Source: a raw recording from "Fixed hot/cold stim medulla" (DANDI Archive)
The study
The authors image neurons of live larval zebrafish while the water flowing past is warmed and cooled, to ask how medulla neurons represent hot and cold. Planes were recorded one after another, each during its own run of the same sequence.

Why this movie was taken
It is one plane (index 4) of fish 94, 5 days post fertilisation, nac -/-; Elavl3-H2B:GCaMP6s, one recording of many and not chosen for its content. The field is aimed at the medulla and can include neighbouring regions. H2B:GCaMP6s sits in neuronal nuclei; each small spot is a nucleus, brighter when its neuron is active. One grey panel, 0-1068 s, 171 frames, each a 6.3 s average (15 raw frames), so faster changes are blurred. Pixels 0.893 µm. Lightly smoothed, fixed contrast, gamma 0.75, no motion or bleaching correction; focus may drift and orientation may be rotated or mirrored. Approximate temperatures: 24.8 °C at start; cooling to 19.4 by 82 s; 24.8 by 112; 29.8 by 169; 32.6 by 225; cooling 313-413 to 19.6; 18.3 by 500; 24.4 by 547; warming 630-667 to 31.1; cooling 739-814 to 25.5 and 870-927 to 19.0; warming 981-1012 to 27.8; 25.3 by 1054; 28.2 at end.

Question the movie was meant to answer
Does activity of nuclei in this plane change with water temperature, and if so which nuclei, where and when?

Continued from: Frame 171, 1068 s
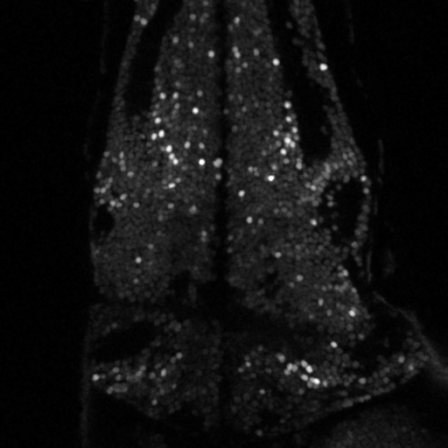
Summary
Medullary neurons receive temperature-related input, probably relayed from trigeminal and spinal sensory neurons, and their nuclear calcium reports the resulting activity. Partly separate populations appeared on top of ongoing activity. Neurons around the lateral neuropil pockets brightened in all three main coolings (38-82, 346-440 and 892-942 s), then dimmed on rewarming or, at the large pocket especially, during continued cold, consistent with adaptation; parts of the rim also joined in heat. A column flanking the midline toward the spinal cord joined all three coolings, adapted less and was lost on rewarming. The probable cerebellum, including a chain along its edge, also brightened and adapted in each cooling, most strongly in the second. Neurons along one neuropil strip, with a mixed counterpart opposite, strengthened in warmth (157-327 and 647-742 s) and quieted during cooling. Some were already active near baseline, so warmth probably adds to ongoing drive. A lateral group beside the small pocket responded more briefly to warming, and a single midline cell tended to be dimmer in heat than in cold. Movement, stronger in hot water here, and slow shifts of the sampled layer altered many apparent responses.

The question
Partly answered: activity in this plane very probably changes with temperature. The best evidence for cold is the repeated recruitment around the pockets and in the midline column at 57-82, 396-433 and 892-942 s, with sharp nuclei in the later two; the cold gains of the midline column and cerebellum recur in two neighbouring planes of this fish, recorded separately, so layer drift cannot explain them. For warmth, the strip-side cluster stays strong at 188-201 s, in sharp frames while the water eased from 29.8 to 28.6 °C, and through the later hot hold, favouring level over rate. Cold responses depend on both falling temperature and cold, in proportions this sequence cannot separate. Activation at 584 s without a programmed change shows that behaviour can mimic a response. Individual nuclei need motion-corrected traces and repeated trials.

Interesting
1. A lateral row near the cerebellum on the small-pocket flank brightened greatly only in the second cooling, from about 32 °C. It rose mostly while the water was still near baseline, peaked about 409 s, and barely responded to the third cooling from 24.5 °C to similar cold; slower cooling from 31 °C gave a small rise. Neighbouring planes show the same order of sizes. It may signal a large fall, or cooling after heat. Confidence is moderate. Identical coolings from different starting temperatures would test this.

2. Rewarming at 986-993 s quieted cold-linked neurons below baseline, before warm-linked cells clearly strengthened. Cold drive may simply be withdrawn, or rising temperature may inhibit it. Confidence in the order is moderate, and in inhibition low. Faster imaging with inhibitory neurons silenced could separate these.

3. Paired medial columns brightened with lengthwise smearing at 220-226, 584-603, 628-641 and 685-742 s, and faded within about 12 s when it stopped at 603-616 and 641-647 s. The layer did not change in step with them, so they are probably motor-linked. In free swimming, larvae make fewer bouts below 26 °C and turn more as water warms [PMC8456632], so temperature may act on them through behaviour. Confidence is moderate. Tail recording, or paralysis with motor-nerve recording, would decide.

